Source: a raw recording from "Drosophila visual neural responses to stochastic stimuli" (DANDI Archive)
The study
The authors image neurons of the motion-detection circuit in the optic lobe of living fruit flies by two-photon microscopy during visual stimulation. They alter ion channel expression in single cell types to ask how the timing of excitatory and inhibitory inputs bears on the speed tuning of motion detection.

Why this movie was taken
It is one of many recordings, not chosen for its content, and may be uneventful. It shows a control female with no manipulation listed; other flies in the collection carry RNAi against the calcium channel cacophony in CT1. Lobula terminals of the inhibitory amacrine cell CT1 express GCaMP6f (brighter when calcium rises; excitation 930 nm). One grey fluorescence panel, enlarged 2x; scale not recorded. The clip runs 0 to 59.69 s, 195 frames, each averaging 4 raw frames (8689-9468 of 11577) at a stated 13 Hz, so about 0.31 s apart; faster changes are blurred. Contrast is fixed, with 1 px smoothing. Stored frames appear already motion-corrected; 40 raw frames with large shifts were moved back, so black margins and jumps may remain. Bleaching is uncorrected. The stimulus during the clip is not stored; horizontal stripes or uniform flicker are probably stray stimulus light.

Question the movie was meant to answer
Does fluorescence in the CT1 terminals change over the minute, and if so where, when, and separably from stray light, noise or movement?

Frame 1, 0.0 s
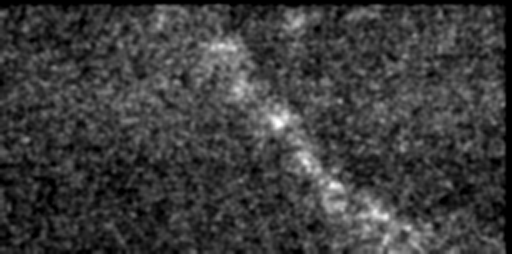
The beaded band crossing the field is a row of CT1 terminals in the lobula, presumably in its first layer. In other work, each optic lobe has a single CT1, a wide-field GABAergic amacrine cell that sends a terminal into nearly every retinotopic column of medulla layer 10 and lobula layer 1. Thin, electrically resistive neurites join these terminals, so each behaves almost like a small local neuron. In the lobula, Tm1 and Tm9 drive the terminals when light dims, calcium rises through voltage-gated channels such as cacophony, and released GABA inhibits T5 dendrites, helping make them selective for the direction of dark-edge motion. When that inhibition arrives relative to excitation should affect which speeds T5 prefers. This control fly has its channels intact and gives the reference for that calcium signal.

At this moment GCaMP6f fluorescence is modest and uneven: one terminal mid-row is brightest, several clumps follow it along the layer, and the row is fainter and more diffuse beyond it at the other end. The spaced clumps probably correspond to columnar terminals, though some may merge. The brightest may hold more calcium, or simply more indicator or a better position in the focal plane; one noisy frame cannot tell, so activity must be judged from changes over time.

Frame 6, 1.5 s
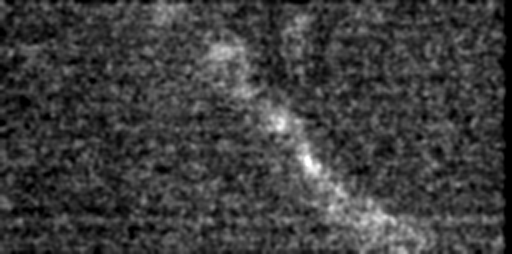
The CT1 terminals show no calcium rise or fall over this 1.5 s that stands clear of frame-to-frame flicker. The next terminal along from the mid-row one is now the brightest, but it also brightened at 0.6 s and weakened again, so one high frame is not yet a response. No brightening travels along the row or lifts all the terminals together.

The mid-row terminal stays conspicuous throughout, so its brightness is not just noise in one frame; steady calcium, more indicator or better focus remain possible. Clumps farther along blur and resharpen without a consistent trend, which noise or slight movement could explain.

GCaMP6f signals typically fade within several hundred milliseconds, so a brief local response could fill only one or two of these averaged frames and resemble flicker. The surrounding tissue dims around 0.9 s and faint stripes cross it now, probably stray stimulus light, so only brightening beyond the nearby background should count as calcium.

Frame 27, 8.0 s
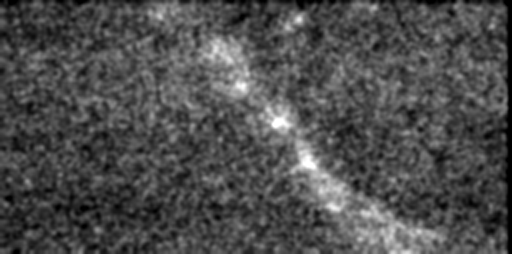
The CT1 terminals dim together and then brighten together, the first change here that stands clear of flicker. Above local background, the mid-row terminal and its neighbour reach a low between about 3 and 4.6 s, then climb until at 6.8 to 8.0 s they are roughly 40 to 50% brighter. The faint-end clumps rise by about a third or a little less. The tissue beside the row does not follow, so neither noise nor stray light explains it. If this is calcium, dimming across much of the visual field could drive Tm1 and Tm9 in many columns at once, so that even electrically isolated terminals rise together.

A slow drift through the focal plane could also do this. The row is softest at 3.4 s, during a small sideways shift, although it does not become narrower or wider as it brightens. A terminal toward the far end of the row behaves differently: it already stands out at 3.7 s, while the mid-row terminals are near their lowest, and changes little overall. That could reflect separate input to its column, or tilt. Stripes are present from 1.5 s and gone by 6.8 s, late in the climb, so the stimulus light changed state after the recovery had begun. No brightening travels in order along the row.

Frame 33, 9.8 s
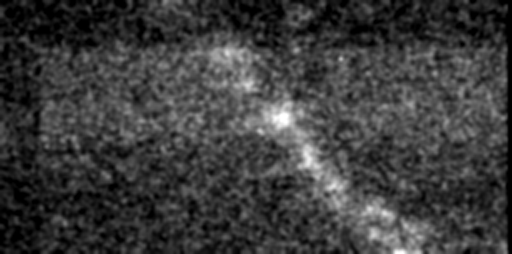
The CT1 terminals hold the higher fluorescence reached by 8.0 s, with flicker in definition on top of it. Several neighbouring terminals become compact and bright together at 8.6 to 8.9 s, blur into a continuous band at 9.2 s, when the mid-row terminal's neighbour loses about 15%, and partly separate again at 9.5 s, when it has recovered. A loss and return within 0.6 s, shared by several terminals, suggests small movement through the focal plane more than a calcium transient decaying in one column.

The mid-row terminal remains conspicuous throughout, so its prominence more likely reflects indicator content, position or sustained calcium than a transient. A thin link between two terminals at 8.6 s might be their connecting neurite, but it is not resolved again.

At 9.8 s straight-edged margins appear on two sides, and a band of extra light crosses labelled and unlabelled tissue alike before ending at a sharp line partway along the row. One realigned raw frame carrying a burst of stray light would produce both. The mid-row terminal's brightness in this frame is therefore especially poor evidence for calcium.

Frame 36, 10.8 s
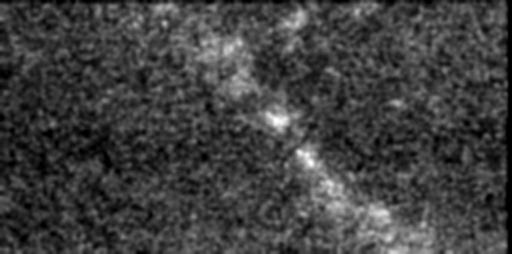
CT1 shows no calcium change that outlasts a brief displacement, and the displacement may not be a movement of the brain at all. At 10.5 s realignment has emptied wide margins on two sides, a shift of more than a third of the field's height, and by 10.8 s the full field is back with the row on the same line. The shift runs almost exactly along the row, the direction in which a chain of similar terminals is hardest to align, and the displaced tissue is brighter with stray light. Flickering light over a dim row could therefore have misled motion correction. A proboscis or brain-muscle contraction remains possible, but it would have to slide the lobula along that line and keep it in focus.

The terminals at the faint end fall outside the imaged area at 10.5 s, so their absence does not mean a fall in calcium. The mid-row terminal stays bright before, during and after, favouring steady indicator or resting calcium over a transient. The gap between it and its neighbour is clearer at 10.8 s, but the neighbour has not clearly brightened. The patch off the row, seen at 10.2 and 10.8 s, may be another CT1 process.

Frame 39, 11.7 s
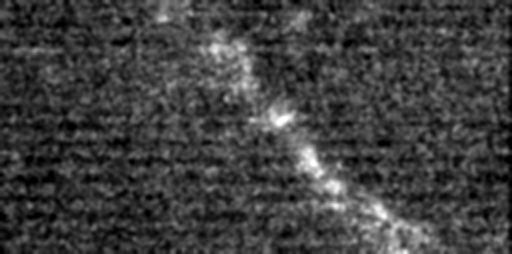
The field is displaced again along the line of the row, and CT1 brightens modestly once it returns. Faint margins at 11.1 s and wide empty ones at 11.4 s lie on the same two sides as before. Light in the tissue is clearly raised at 11.1 s and uneven at 11.4 s, so motion correction slipping along the row under flickering light explains the shift at least as well as repeated body or brain movement, which is not visible here.

By 11.7 s the full field is back and the terminals lie where they did. The row stands about 15% higher above its background than at 10.8 s, with the neighbour of the mid-row terminal gaining most. The clumps at the faint end also sharpen. A rise shared by several columns could be calcium, if Tm1 and Tm9 were driven across them, but it arrives in the same frame as the return to register, so recovered alignment or focus could produce it too.

Stripes, probably stray stimulus light, reappear at 11.7 s, and the displacement has ended. They cross tissue and terminals alike, so they are not themselves evidence of CT1 activity, but they show that the stimulus light has changed. The mid-row terminal stays bright throughout.

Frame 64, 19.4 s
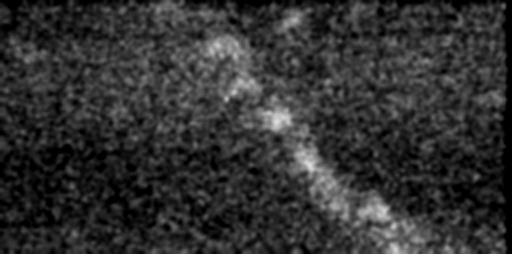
The CT1 terminals show a modest shared rise in this interval, graded along the row. They start high, sag between 13.2 and 16.3 s, and from 16.6 to 19.4 s stand about 8% higher above background than during the sag. The faint-end clumps gain most, roughly 13 to 17%, the mid-row terminal and those just beyond it about 8 to 13%, and the terminals farthest from the faint end hardly change. At 16.9 s a single-frame peak sits on top of this. If it is calcium, Tm1 and Tm9 could be driving one stretch of columns more than the rest, which fits terminals that act locally.

The peak itself is weak evidence, because the surrounding tissue brightens with it and it is lost by the next frame. The smaller step beneath it outlasts that extra light. Softening at 19.4 s makes the row look dim, but its fluorescence has not fallen much, so the loss there is of sharpness, probably through focus. The same slight tilt could grade brightness along the row.

The stripes fade near 16.6 s, as the step begins, which could link it to a change in the stimulus, though one coincidence cannot show that. The large displacements do not recur in these frames.

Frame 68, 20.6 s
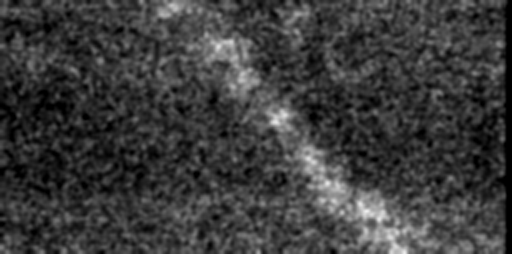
The field is displaced again along the row, and CT1 shows no calcium rise that outlasts it. At 20.0 and 20.3 s realignment leaves wide empty margins on the same two sides as at 10.5 and 11.4 s, and by 20.6 s the full field is back with the terminals in their former places. As before, the stripes are absent, the light on the tissue is uneven from frame to frame, and the displaced tissue is brighter. That repeat of circumstances favours motion correction slipping along the row under stray light. A proboscis extension or a contraction of muscles that pull on the brain could follow the same stimulus light, but neither is visible.

The mid-row terminal is compact and bright at 20.0 s but weaker at 20.3 s, while terminals farther from the faint end sharpen into small points. Activity passing between columns could look like this, but averaging raw frames with different displacements, or a small change of focus, is more likely. Several separate edges in the margins at these times show that the averaged frames were not all shifted alike. The faint-end terminals leave the imaged area at 20.0 s, so their disappearance says nothing about calcium.

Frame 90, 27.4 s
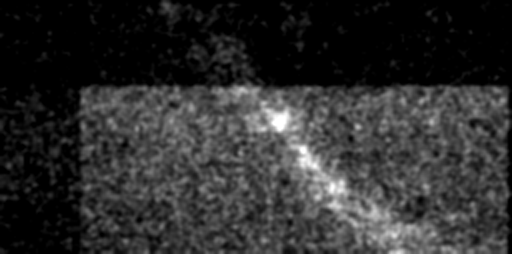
The CT1 terminals dim and recover while the row stays in place. The mid-row terminal and its neighbour are bright at 21.8 s. Both then fall, and the row reaches its low at about 23.4 to 23.7 s. The neighbour stays low through about 25 s, while by 26.5 to 27.1 s the mid-row terminal exceeds its earlier level and the neighbour has partly recovered. From low to high the row gains about a quarter above its background. The stripes begin near 22.2 s as the fall starts and persist into the recovery, so stray light does not track it. Reduced and then restored Tm1 and Tm9 drive could cause this, but slow movement through focus could too. The faint-end clumps become diffuse from 24.0 s and change less, which fits either separate columns or tilt.

At 27.4 s, just after the stripes have gone, the field is displaced along the row once more, with extra light on the displaced tissue. The faint-end terminals survive only as a ghost in the margin, so some of the averaged raw frames were probably undisplaced. Their dimness there is not a fall in calcium. A brief movement remains possible, but faulty alignment under changing light fits better. The off-row patch persists before the shift, supporting a real labelled process.

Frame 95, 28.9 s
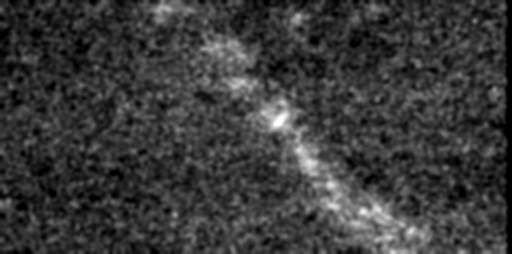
A second, longer displacement follows, and CT1 shows no calcium response that outlasts it. The row is back at 27.7 s, then realignment empties the same two sides from 28.0 to 28.6 s, about 0.9 s. Throughout, the shift keeps nearly the same size and again runs along the row. A lobula held by a proboscis extension or brain-muscle contraction could stay displaced like this, but so could motion correction locked onto the wrong stretch of a repeating row, and the flickering stray light with no stripes makes that the more economical reading.

The row's form does vary: a thin process reaches sideways from the mid-row terminal at 28.0 s, and that terminal and its neighbour join in a continuous streak at 28.6 s. Slight real movement through focus could be superimposed, or these may be CT1 neurites emerging from noise; the sideways process appears only once.

The mid-row terminal is lower at 28.0 s and higher at 28.3 s, but only as the light and the averaging also change, so this cannot count as calcium. By 28.9 s the faint-end clumps and off-row patch are back, so their absence was lost coverage.

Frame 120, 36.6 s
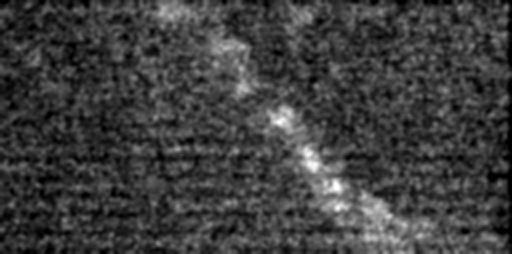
The CT1 terminals now give the strongest candidate so far for a shared calcium rise. Between 32.0 and 32.3 s the whole row steps up, holds a nearly flat plateau through 34.5 s, and drops back by 34.8 s. Above background it gains about 17%: the mid-row terminal and one beyond its neighbour about a quarter, the neighbour and the larger faint-end clump about a fifth, the far terminals less. The gain lies on the terminals themselves, while the tissue beside them gets no brighter and the row keeps its width. The stripes return as the step begins, but they continue after it ends, so stray light is a poor explanation. Sustained dimming across many columns could drive Tm1 and Tm9, and so CT1, in this way, and GCaMP6f is fast enough for both edges.

Focus is the main alternative. The row holds its position at the onset, but it shifts slightly at 34.8 s, just as the brightness falls, so the end at least may be movement.

Smaller changes surround this. Two small terminals beyond the neighbour are distinct at 30.2 s and nearly lost at 31.4 s, the row is diffuse at 35.4 s, and compact spots return in the same places by 36.6 s. These remain within what flicker and slight tilt could produce, and nothing travels along the row.

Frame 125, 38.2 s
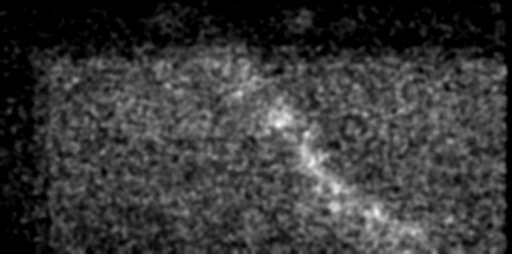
The CT1 terminals dim and regain definition together here, so these changes do not single out one column. The compact spots of 36.6 s, including the mid-row terminal, all weaken by 36.9 s as the stripes fade, and the row loses about a sixth of its brightness above background. GCaMP6f can decay nearly that fast, so a shared fall in calcium is possible, but a small sideways shift in the same frame makes loss of focus as likely. At 37.5 s the mid-row terminal and its neighbours brighten again, beyond the gain in the surrounding tissue, yet the rise has gone by 37.8 s.

Near the end opposite the faint clumps, different spots stand out at 36.9, 37.2 and 37.8 s. They advance and then jump back, so they do not show activity travelling between columns.

At 38.2 s another displacement empties the same two sides, again along the row, soon after the stripes have gone and with brighter stray light on the displaced tissue. The faint-end clump and off-row patch remain as ghosts in the margin, so some averaged raw frames were probably undisplaced. Faulty motion correction is the likelier cause, though head or brain movement is not excluded.

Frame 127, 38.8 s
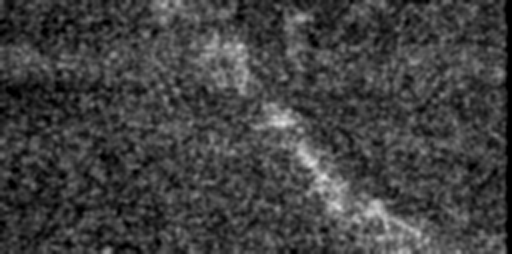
The displacement ends and the row returns to register, with no CT1 calcium rise that outlasts it. The faint-end clump is lost completely at 38.5 s, without the ghost seen at 38.2 s, so all the averaged raw frames were probably displaced; by 38.8 s the full field is back. The shift therefore lasted roughly 0.3 to 0.6 s. The extra light on the tissue fades as the shift ends, which fits a run of frames misaligned under stray light better than a short proboscis or brain-muscle contraction, although a startle to the same light could in principle produce both.

The mid-row terminal spreads at 38.5 s while its neighbour becomes compact and brightest, then the neighbour loses about a quarter of its brightness above background by 38.8 s. One column could be responding briefly, but the switch falls within the shift, so a change of focus or alignment is more likely. The row as a whole is rather dim at 38.8 s.

At the end opposite the faint clumps, fine strands appear at 38.8 s, possibly neurites linking terminals, though one noisy frame cannot establish that. The off-row patch returns in its usual place, further supporting a fixed labelled process.

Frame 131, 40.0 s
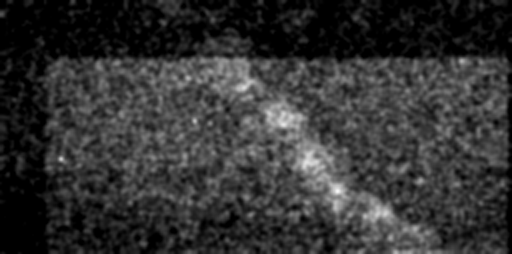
The CT1 terminals brighten together before the field is displaced again, a candidate calcium rise shared along the row. From a low at 38.8 s the row gains about a quarter above its background by 39.4 s and holds it at 39.7 s. The mid-row terminal turns from broad and weak to compact, its neighbour gains most, and the far terminals and faint-end clumps rise too. The row is in register throughout, and the surrounding tissue is no brighter than at 38.8 s, so stray light alone is a poor explanation. Dimming across many columns could drive Tm1 and Tm9 this way. But the low at 38.8 s came directly after a displacement, so part of the rise may simply be a return to focus.

At 40.0 s the same two sides empty, only about 1.5 s after the last shift and again along the row, while extra light falls on the tissue. A faint-end ghost remains, so some raw frames were probably undisplaced. The mid-row terminal broadens and the row weakens, but alignment and light change in the same frame, hiding any GCaMP6f decay. The fine strands of 38.8 s are not clearly resolved again, leaving them unconfirmed as neurites.

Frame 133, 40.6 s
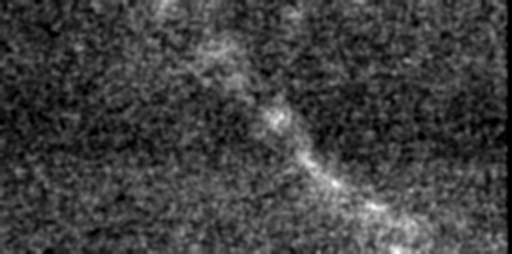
The mid-row CT1 terminal changes shape rather than showing a clear calcium pulse. It goes from broad at 40.0 s to compact and clearly brightest at 40.3 s, then softens by 40.6 s, yet its total fluorescence above background has not fallen at 40.6 s. Stray light is strongest at 40.3 s, across tissue and terminals alike, and margins are only partly filled then, so displaced and undisplaced raw frames were probably averaged together. Extra light, alignment and focus explain the brief sharp spot better than a rise and fall in one column would.

The neighbour does weaken over the same interval, by about a sixth. Loss of Tm1 and Tm9 drive to its column could do that, but it falls within the displacement and cannot be separated from it.

By 40.6 s the full field is back and the terminals beyond the mid-row one have narrowed into a fine, nearly continuous strand with small bright points. That change of shape points to a different focal plane and makes linking CT1 neurites more plausible than the unconfirmed strands at 38.8 s did. The off-row patch returns in place. Light and dark bands across the tissue probably reflect stray light.

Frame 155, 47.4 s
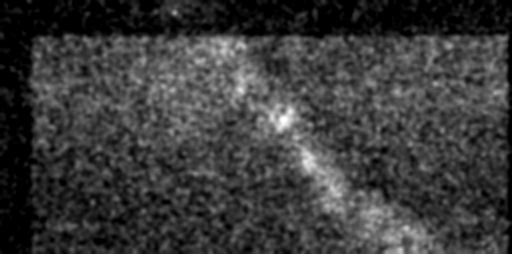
Several CT1 terminals brighten together and stay bright for about four seconds, a sustained candidate calcium rise. Between 41.8 and 42.2 s the mid-row terminal steps up. From then to 46.2 s it averages about 16% higher above background than before, its neighbour and the next terminal about 20 to 25% higher. The terminals farthest from the faint clumps do not rise, and the larger faint-end clump changes little. Individual spots look compact at 42.8 s and merge into a band by 44.0 to 45.2 s, but the merging is not a fall, since fluorescence stays up. Sustained Tm1 and Tm9 drive to one stretch of columns would fit terminals that act locally.

Stripes return at 42.2 s, as the rise begins, so it may follow a change in the stimulus. They cross tissue as well as terminals and cannot select these few, but a slight tilt bringing the middle of the row into focus could. The fine strand of 40.6 s is a beaded row again by 41.8 s, which shows that the focal plane had been changing.

At 47.1 to 47.4 s, after the stripes have gone, the field is displaced along the row again. Haze beside the faint clumps brightens with the surrounding tissue, favouring stray light over CT1 calcium.

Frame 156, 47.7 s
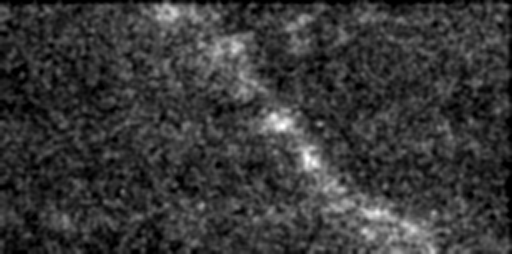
The displacement ends within one averaged frame and the row returns to register, with no CT1 calcium rise that stands apart from it. The faint-end clumps and the off-row patch are back in their usual places, so their loss at 47.4 s was again missing coverage.

The haze beside the faint clumps fades as the shift ends, and tissue across the field dims with it. A calcium signal confined to CT1 terminals would not dim the surrounding tissue this way. Extra stray light during the displaced frames explains the haze directly, and may explain the displacement too, because raised light over a dim row can pull motion correction along it. Brain movement bringing out-of-focus fluorescence into view is a weaker explanation, since light has risen over the tissue in the earlier displacements as well.

The mid-row terminal stays bright. Its neighbour contracts from a streak to a compact spot, while the row beyond narrows to a thinner, beaded line. A local calcium rise in the neighbour's column is possible, but its gain in brightness is little more than frame-to-frame noise, and sharpening of several terminals at once as the shift ends fits recovered alignment or focus better.

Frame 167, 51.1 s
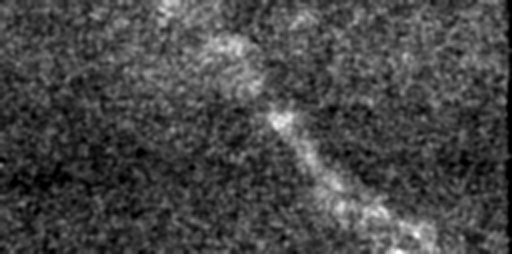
The mid-row terminal's neighbour gives a candidate for a slow local calcium fall, because it fades on average while the terminal beside it does not. It is compact and bright at 47.7 s and still distinct at 48.9 s. From 49.2 to 51.1 s it averages about 14% lower above background, though it flickers back at 49.5 and 50.2 s, so the change is a drift rather than a sudden drop. If calcium, Tm1 and Tm9 drive to that column could have waned; stray light would not pick out one terminal.

A slight tilt remains a strong alternative. Small realignments continue from 48.9 s without a large displacement, and the next terminal stands out at 48.9 and 49.8 s but blurs at 50.5 s. A terminal at the imaged edge also comes and goes, probably by crossing that edge. By 51.1 s much of the row is a smooth strand, which favours a changed focal plane, and tissue brightens around the faint clumps, so their brightness is not evidence of calcium. The stripes remain absent and the light on the tissue varies from frame to frame, which adds to the uncertainty in any single frame.

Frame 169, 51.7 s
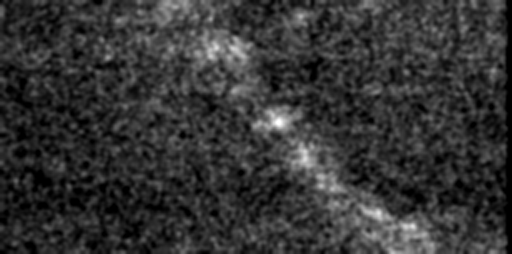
The mid-row CT1 terminal and its neighbour regain definition together, which weakens the candidate calcium fall reported in the neighbour at 51.1 s. The mid-row terminal broadens at 51.4 s while the row beyond it stays a continuous strand. By 51.7 s both terminals are compact and bright, with a gap between them. The surrounding tissue darkens over the same interval, so added stray light cannot explain the sharpening. If Tm1 and Tm9 excited both columns at once, calcium could rise this fast. However, the row beyond also narrows and the faint-end clumps change form, so a shared return to focus fits better.

A short arm beside the mid-row terminal at 51.7 s may be a CT1 process like the one at 28.0 s, though one noisy frame cannot establish that. The terminal at the imaged edge disappears by 51.7 s, probably by leaving the field. No large displacement occurs.

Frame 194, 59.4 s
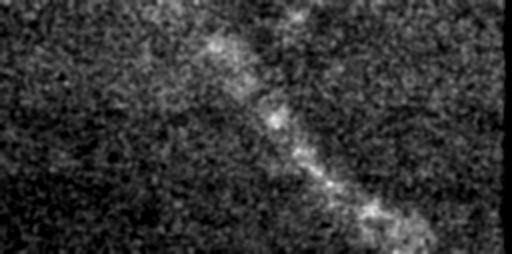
The CT1 terminals farthest from the faint clumps give the clearest local candidate, a transient with a visible decay. They form a bright streak at 52.9 to 53.5 s, are weak at 55.1 to 55.4 s, then jump to their brightest at 56.0 s, about half again as bright above background as during the dip. They fade over roughly the next second. The mid-row terminal, its neighbour and the faint-end clumps do not share the jump. Dimming in those columns could drive Tm1 and Tm9 locally, and a fall over about a second is plausible for GCaMP6f. However, the dip before it coincides with a small shift that trims the nearby edge of the field, and at 56.0 s the streak is thin as well as bright, so a focal shift could produce the same sequence. Stray light would not select these terminals.

A broader rise follows the disappearance of the stripes near 57.2 s. From 57.5 to 58.5 s the whole row, faint-end clumps included, is raised, and by 59.1 s it has lost nearly a fifth. Drive shared by many columns could do this, but no displacement-free measure of focus exists to exclude tilt, and the row thins toward a strand by 59.4 s. The mid-row terminal is compact through 58.5 s and weaker by 59.4 s.

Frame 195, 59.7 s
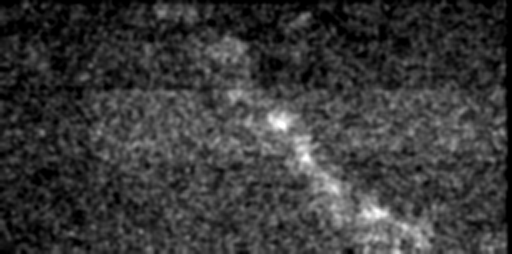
The clip ends with one more partial displacement, which accounts for the opposite changes along the CT1 row. The faint-end clumps and the off-row patch dim, and a straight step in brightness separates them from the mid-row terminal, but a matching edge runs at right angles to it near the side of the field. Those two edges form the corner of a realigned raw frame, displaced along the row as in the earlier bouts. That frame contributes nothing beyond its edges, so the clumps and patch have lost coverage rather than calcium.

Inside the corner, tissue and terminals alike are brighter, in a band that ends partway along the row, so the displaced frame probably carried a burst of stray light. No boundary of CT1 columns would cut across labelled and unlabelled tissue like that. The mid-row terminal looks broader and brighter than at 59.4 s, but it gains no more than the tissue beside it, and neither does its neighbour. There is therefore no good evidence that Tm1 and Tm9 have raised calcium in either column here. The stripes are absent, as in the other displacements, and CT1 itself shows no separable change before the clip ends.

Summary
In other work, CT1 is a wide-field GABAergic cell whose lobula terminals act nearly as separate local units (PMC7069908). Tm1 and Tm9 feed them (PMC6338461) and they respond when light dims; calcium probably enters through channels such as cacophony, and GABA inhibits T5 dendrites. Here, GCaMP6f shows a beaded row of terminals keeping the same places from 0 to 59.7 s, with the mid-row terminal and its neighbour usually strongest.

Against this baseline the row's fluorescence rises and falls over seconds, mostly in many terminals at once: low at about 3 to 4.6 s, up by roughly 40% or more mid-row at 6.8 to 8.9 s, low again near 23.5 s, and highest on a plateau from 32.3 to 34.5 s. More local changes include the middle of the row at 42.2 to 46.2 s and a brief peak in the far terminals at 56.0 s. Large displacements at 9.5 to 11.4, 20, 27 to 29, 38 to 40, 47 and 59.7 s are more likely faults of alignment than brain movement. No calcium wave travels along the row.

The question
The movie answers the question partly. CT1 fluorescence does change, separably from stray light and noise: after local background is removed, the row varies smoothly over seconds, while equal areas of unlabelled tissue do not. It is not fully separable from movement. The best candidate is the 32.3 to 34.5 s plateau, about 17% above the preceding level, confined to terminals and with no change in the row's width or in its position at onset. The 42.2 to 46.2 s rise and the 56.0 s peak are weaker. Focus could still explain each one, and the 32.3 s plateau ends with a small shift. Single bright frames, such as 16.9 and 40.3 s, count for little.

Stripes alternate with flickering, stripe-free light about every 5 s. Some changes in the row fall near these switches, but its level does not follow the cycle consistently, so no stimulus response is established. Without stimulus timing or a second focal plane, the absence of one is not established either.

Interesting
Every complete stripe-free interval contains displaced frames, and none falls while stripes are clearly present. The shifts run along the row, and the displaced frames usually carry extra light. Motion correction probably slips along a dim, repeating row when the light flickers; three other flies with the same light cycle but brighter rows show no such shifts. A proboscis or brain-muscle response to the light is the alternative. I am confident of the pattern and fairly confident of the cause. Uncorrected frames and a view of the fly would settle it.

The changes are mostly shared, although CT1 terminals are thought to be isolated. Common input from wide-field dimming would reconcile the two, as would a common shift in focus. Another control fly shows repeated swings of the whole row, so shared change is not peculiar to this recording. A calcium-insensitive red marker in CT1, with recorded stimulus times, would separate calcium from focus.

The mid-row terminal and its neighbour are persistently brighter than most, a labelled patch persists off the row, and fine strands appear at 40.6 and 59.4 s. Indicator content, depth or resting calcium could explain the first; the patch could be another CT1 process or off-target expression, and the strands linking neurites. I am fairly sure of the first two observations and unsure of the strands. A high-resolution z-stack with single-cell labelling, compared with the connectome, could identify them.

